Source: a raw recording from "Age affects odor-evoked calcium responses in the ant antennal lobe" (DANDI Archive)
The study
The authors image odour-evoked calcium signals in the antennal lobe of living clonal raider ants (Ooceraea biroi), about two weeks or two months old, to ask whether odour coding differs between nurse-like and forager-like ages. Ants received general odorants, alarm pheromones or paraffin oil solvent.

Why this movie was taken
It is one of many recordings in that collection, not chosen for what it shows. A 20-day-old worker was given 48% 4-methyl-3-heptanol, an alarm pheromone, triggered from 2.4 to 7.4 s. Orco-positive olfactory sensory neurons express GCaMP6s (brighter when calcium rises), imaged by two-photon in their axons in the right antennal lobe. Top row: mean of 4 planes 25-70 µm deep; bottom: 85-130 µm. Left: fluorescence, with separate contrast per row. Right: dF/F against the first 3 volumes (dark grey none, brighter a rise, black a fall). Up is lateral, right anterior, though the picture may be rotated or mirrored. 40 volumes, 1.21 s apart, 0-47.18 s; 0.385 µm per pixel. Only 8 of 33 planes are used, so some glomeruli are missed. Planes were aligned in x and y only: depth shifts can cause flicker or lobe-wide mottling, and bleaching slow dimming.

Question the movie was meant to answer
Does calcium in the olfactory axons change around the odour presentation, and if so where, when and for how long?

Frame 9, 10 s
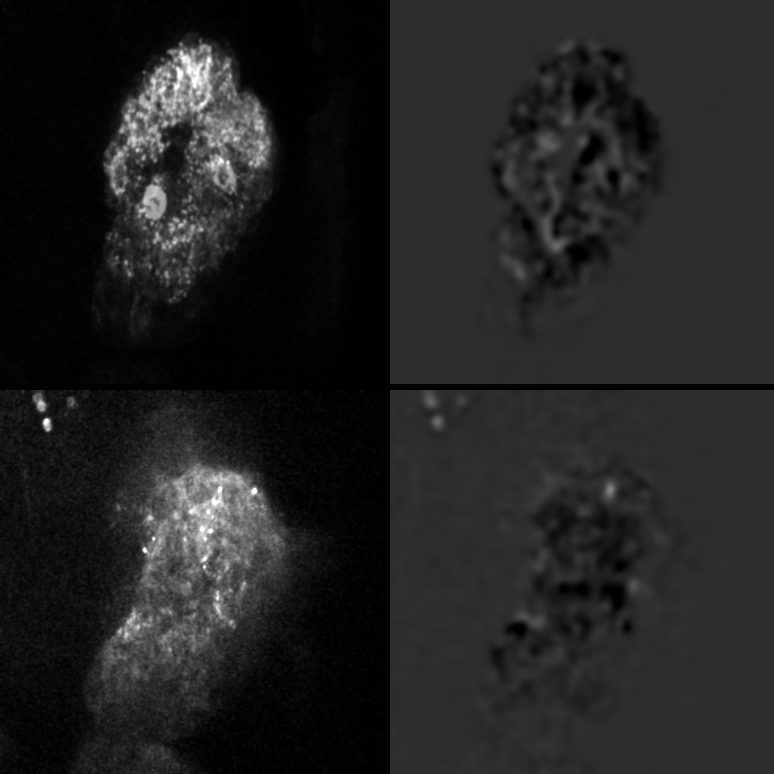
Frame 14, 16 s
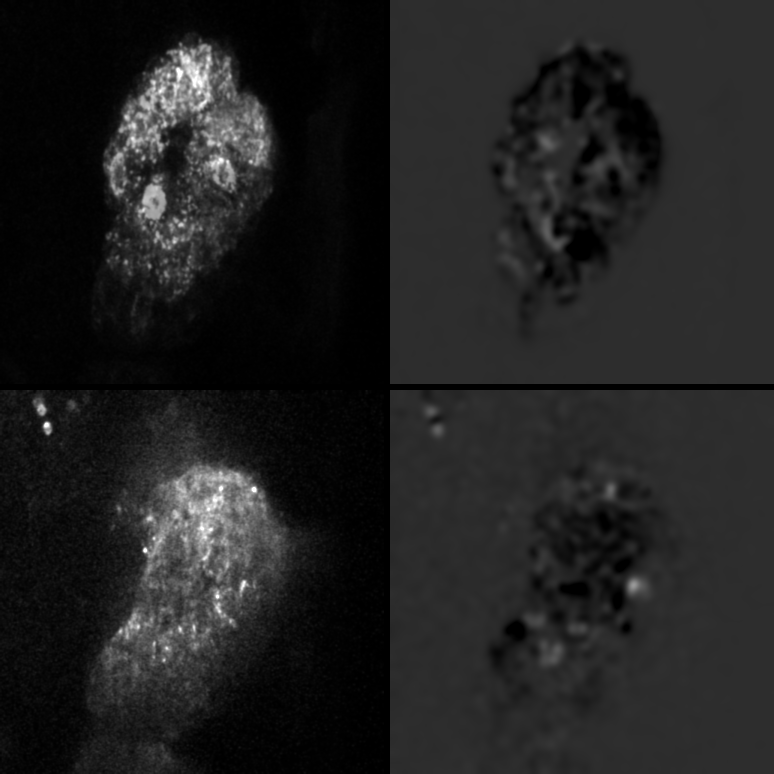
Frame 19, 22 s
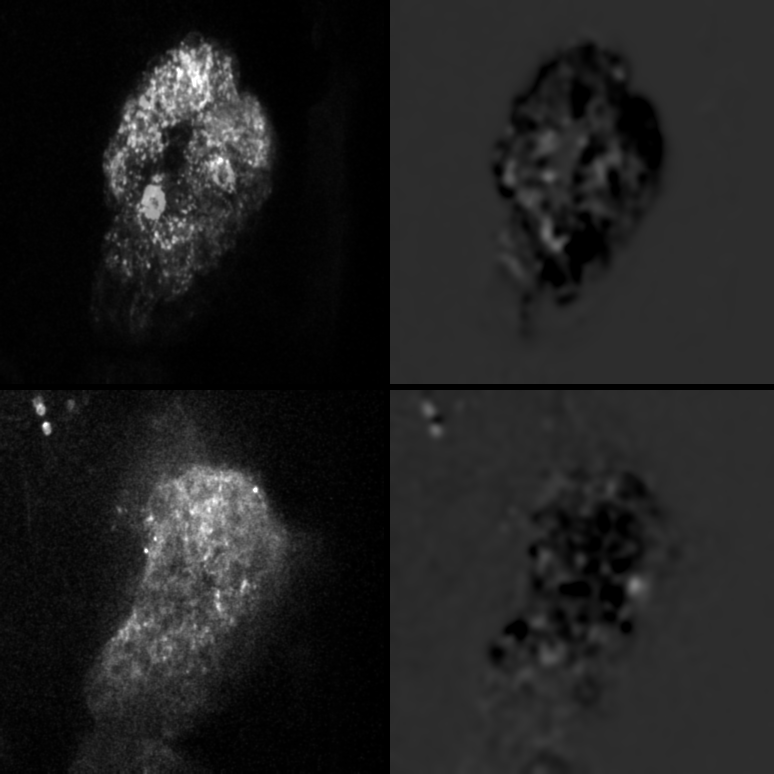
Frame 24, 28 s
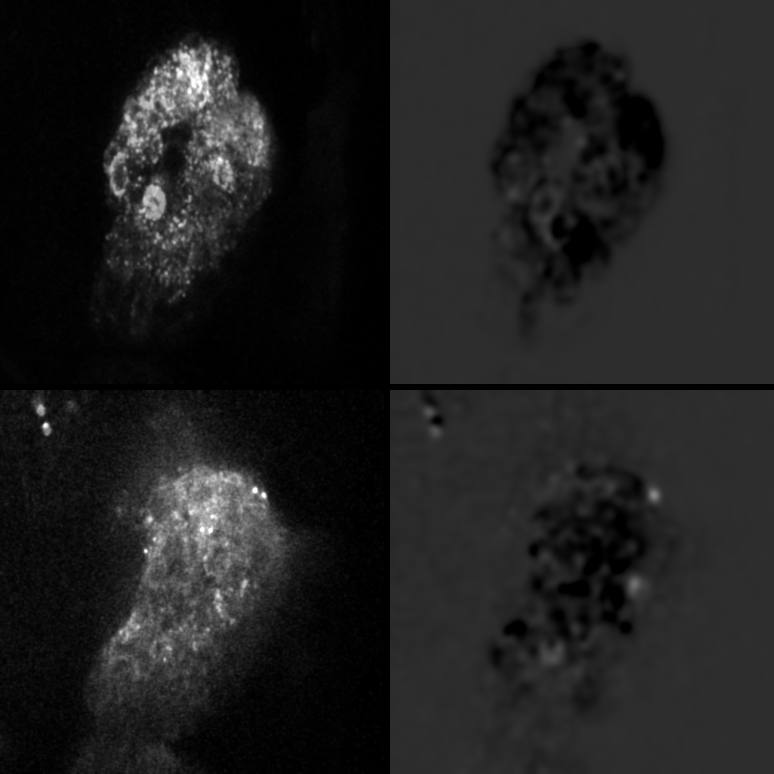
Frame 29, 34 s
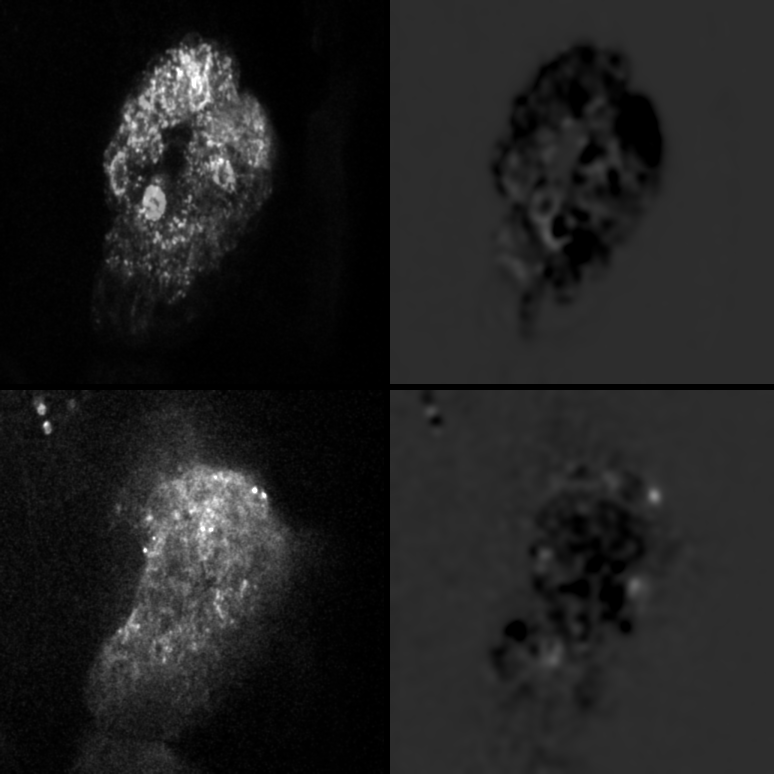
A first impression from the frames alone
Anterior-edge axons brighten only as the odour ends, peak about 8 s later and fade by about 40 s. Seen: a gain emerges at 8.5-9.7 s, is clear by 12 s, is strongest around 15-16 s, stays through the movement at 19-22 s, and then declines gradually. From the notes: raw fluorescence about doubles, and a second trial brightened the same place from about 10 s, more weakly. Repetition in the same place and at a similar time is hard to explain by random jitter, though reproducible pheromone-evoked movement could do it. Inference: possible offset or very slow input, release from presynaptic inhibition, or delayed arrival of vapour at another part of the antenna. The spot lies just outside the ketone-responsive glomerulus described in the notes, so the two alarm compounds may use neighbouring channels with different timing.

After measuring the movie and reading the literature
Late, slow alarm-alcohol response in a few axons
When a young ant smelled an alarm alcohol for five seconds, a tiny group of its smell-nerve endings began to brighten about when the odour ended, peaked seven to eight seconds later and faded over half a minute; this recurred in the ant's one other trial with that odour that we opened, but what causes the delay was not tested.

What could not be tested comes first. There is one pulse length, no solvent movie, no second fluorophore and no vapour measurement, so neither an offset response nor any mechanism for the delay can be shown.

The observation itself holds. In the deep planes of this 20-day-old ant, a strand of sensory axon about 4 x 2 µm near the anterior edge stays flat through most of the alcohol pulse. It starts to brighten at about 7 s, doubles by 15.7 s and returns to baseline near 40 s. Its surroundings and the whole lobe slowly dim. In the one other alcohol trial of this ant that was opened, the same strand lights again, from about 8 s and more weakly, and no other place in the deep lobe repeats comparably (0.67 against 0.21). In the one ketone trial it stays almost dark while the neighbouring glomerulus rises from about 3 s.

Could processing have produced it? Averaging four planes dilutes the signal and hides its depth, and a bright strand sliding between planes could mimic a rise. The strand's changes follow neither texture jumps (r = 0.07 and -0.12) nor the jitter of the bright corner bodies, and rises this strong occur in 4 of 4 alcohol and 0 of 2 ketone recordings, with no mirrored falls. Against this, a slow texture component resembles its time course, the first volume is displaced, and weaker late rises that do not repeat exist. Movement is unlikely, not excluded.

Across ants the evidence is narrower. Choosing spots without regard to timing, onset falls near or after odour end in 3 of 4 alcohol recordings, 2 of 3 ants. In the third ant a ring glomerulus begins during the pulse. That speaks against a strict offset response and for a slow one whose start happens to fall near the end of a 5 s pulse. Slow vapour is the simplest cause; a weak early rise elsewhere in both alcohol trials counts somewhat against it but is ambiguous.

The nearest paper is the source itself (PMC11265976, opened). It describes PG_a, responsive to the alcohol and not the ketone, takes frames 9-14 as peak, and plots time courses in Fig 3. This strand may belong to PG_a; that is inference. Offset and prolonged signals are established in fly olfactory axons (PMC5960692). What remains new is small: a description of a reproducible late onset in one strand of one ant. A pulse-length series with a photoionisation detector would decide its meaning.

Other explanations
1. Slow vapour arrival or build-up of the alcohol (a version of the best explanation that places the lag outside the neurons), about 40%. For: same valves give a fast ketone response. Against: a spot near (222,105) rises at 3.6-6.0 s in both alcohol trials of this ant (+0.35-0.52 and +0.14-0.31), hinting that something had already arrived; but the shapes differ between trials, the brighter part at (220,99) does not repeat, and movement could do it. Top-row early maps do not repeat (r = 0.02).
2. Slow receptor or axonal calcium kinetics (weak drive, stores), about 30%. Fits the gradual rise and long tail.
3. True offset response or release from presynaptic inhibition, about 12%. For: onset within about 1 s of 7.4 s in both trials, and fly precedent. Against: 45120 starts within the pulse, no dip first, rise of 5-9 s.
4. Bright strand shifted into the averaged planes, about 10%. Against: see depth tests and exact repeat. For: slow texture component and unstable first volume.
5. Air or solvent, about 5%. No solvent movie; Methods say each ant was pre-checked with paraffin oil, and the ketone trial with the same switching leaves the strand dark.

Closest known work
PMC11265976 (opened): nearest. Same recordings and compounds, an alcohol-only glomerulus, peak scored after odour end. Left as new: only the description of a late onset in one sub-glomerular strand in two trials.
PMC5960692 (passages opened): fly ORN-axon calcium responses classed on, off or prolonged (medians 25, 44, 27%). Same kind; differs in species, odours, 10 s pulses, and most positive responses returning to baseline within 20 s.
PMC3226658 (passages opened): a 5 s odour recruits a delayed calcium-store component in fly ORN axons, with responses of about 40-90 s; differs because it follows an immediate response.
PMC5186757, PMC4994068 (search results only): cockroach ON/OFF receptor neurons; presynaptic GABA shaping of fly OSN output.
The 2023 ant paper cited as reference 18 could not be opened; two ids tried were not in the collection.

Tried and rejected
- My first draft said late onset in all three ants. Those spots had been picked by a late-rise contrast, which is circular. Re-picked blind to timing, 45120 starts within the pulse; claim narrowed to 2 of 3 ants.
- My first draft also said the early spot at (220,100) simply does not repeat. It fails at that exact place, but a weaker early rise lies 6 px away in the second alcohol trial; now called ambiguous.
- Depth-shift artefact: disfavoured, not excluded.
- Spot as the rim of the ketone glomerulus: rejected; in both alcohol trials that glomerulus falls by 16-17% by 8.5 s, and in the ketone trial the strand position hardly changes.
- Early top-row alcohol responders: 282 (92,316) does not repeat in 249; 35748 (249,195) shows no clear new structure.
- 45120 spot B and 46737 are too jittery for onset timing.

